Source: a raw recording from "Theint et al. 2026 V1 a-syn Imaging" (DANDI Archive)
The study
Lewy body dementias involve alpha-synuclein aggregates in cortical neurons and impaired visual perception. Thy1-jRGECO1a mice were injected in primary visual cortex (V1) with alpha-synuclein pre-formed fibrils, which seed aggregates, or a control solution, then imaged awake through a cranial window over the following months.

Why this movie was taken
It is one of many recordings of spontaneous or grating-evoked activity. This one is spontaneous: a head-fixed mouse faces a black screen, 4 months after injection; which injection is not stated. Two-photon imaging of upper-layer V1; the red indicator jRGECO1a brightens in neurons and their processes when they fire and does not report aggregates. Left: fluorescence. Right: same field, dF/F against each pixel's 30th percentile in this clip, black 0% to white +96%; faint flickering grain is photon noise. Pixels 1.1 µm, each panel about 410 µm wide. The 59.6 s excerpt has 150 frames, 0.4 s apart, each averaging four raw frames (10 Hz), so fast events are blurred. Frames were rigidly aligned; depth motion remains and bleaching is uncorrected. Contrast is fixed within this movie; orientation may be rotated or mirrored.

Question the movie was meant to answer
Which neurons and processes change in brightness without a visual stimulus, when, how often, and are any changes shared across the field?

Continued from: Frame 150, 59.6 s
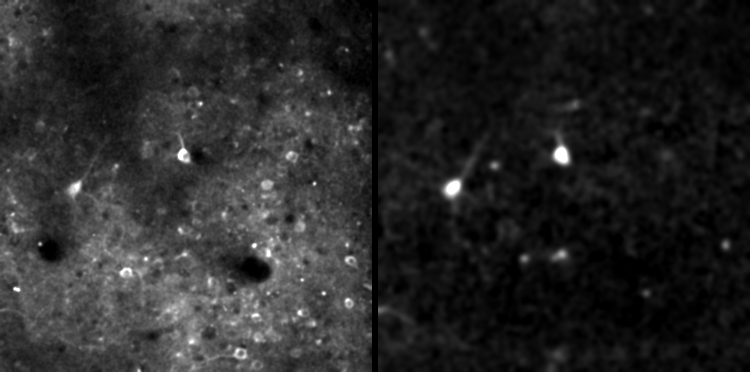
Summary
Neurons in upper-layer V1 admit calcium when they spike. jRGECO1a reports this as brightening in somata and sometimes dendrites, then dims within a fraction of a second as calcium is cleared, so bouts lasting seconds mean continued or repeated spiking. Without a visual stimulus, firing here was sparse, with small groups active in turn. The field began nearly quiet (0.0 s), then scattered cells rose (0.8 s) and neurons near the larger vessel burst (2.0–7.2 s), followed by a third cell at 9.2 s.

One neuron, the distant cell near the smaller vessel, dominated the clip. It fired with a ring-shaped soma against the small mid-field vessel at 10.8–14.4, 15.6, 28.8–30.4, 39.2–40.4 and 56.4–59.6 s, largely alone at 16.8–19.6 s, and in repeated bursts at 22.0–28.4 s. Two neighbouring neurons lit up at 20.8 s, and an edge cell and mid-field soma at 35.6–36.0 and 40.8–41.6 s. Weak field-wide rises came and went, the largest at 41.2 and 59.2 s.

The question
The movie answers this partly. It clearly shows which structures changed: a minority of somata, some with dendrites, while many bright rings stayed near baseline. The distant cell is clearest, above +20% for nearly half of the clip, with its partner up for about 30%. Timing is good to about 0.4 s, but bursts cannot be converted to spike counts, and 59.6 s is too short for reliable rates.

Some changes were shared. The two pairs were each better aligned in true time than after any tested time shift, and the felt of processes rose by 4–8% at 0.8, 9.6, 10.8, 15.6, 18.4, 20.0, 41.2, 52.0 and 58.4–59.6 s. During the rises at 9.6, 18.4, 20.0 and 41.2 s, inactive bright structures kept their contrast and did not brighten in full proportion, which argues against depth motion or a general brightness change. The rises at 10.8 and 59.2 s came with sideways tissue jitter, so motion could add to those. One mouse of unstated treatment cannot show an effect of alpha-synuclein.

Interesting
1. The distant cell and its ring-shaped partner repeatedly fire together, often while the tissue jitters (10.8–14.4, 30.0–30.4 and 56.0–59.6 s), whereas the distant cell's strong solo firing came with steady tissue. Movement or arousal may recruit the pair, but they also fired together with little jitter at 15.6, 39.2 and 50.8 s, so this cannot be the whole cause. I am fairly sure of the recurrence and moderately sure of the link to jitter, which is only a proxy for movement. Longer recordings with pupil and running measurements could check it; paired recordings could test for a connection.

2. Two neurons about 24 µm apart near the larger vessel fire separately at 2.0 and 4.8 s, yet together at 20.8 s. They may share local input that only sometimes reaches both. My confidence that they are two cells is high, but low on the cause. Longer recordings would show whether they coincide more than chance.

3. The rounder, evenly filled cell stays bright in the fluorescence but never rose above about +15%. It may be grazed by the focal plane, hold indicator that no longer senses calcium well, or be a silent cell; nuclear filling was not seen in published Thy1-jRGECO1a lines [PMC6181368]. My confidence is low. A z-stack, visual stimulation, and later staining for nuclear indicator, lysosomes and phosphorylated alpha-synuclein would test this.

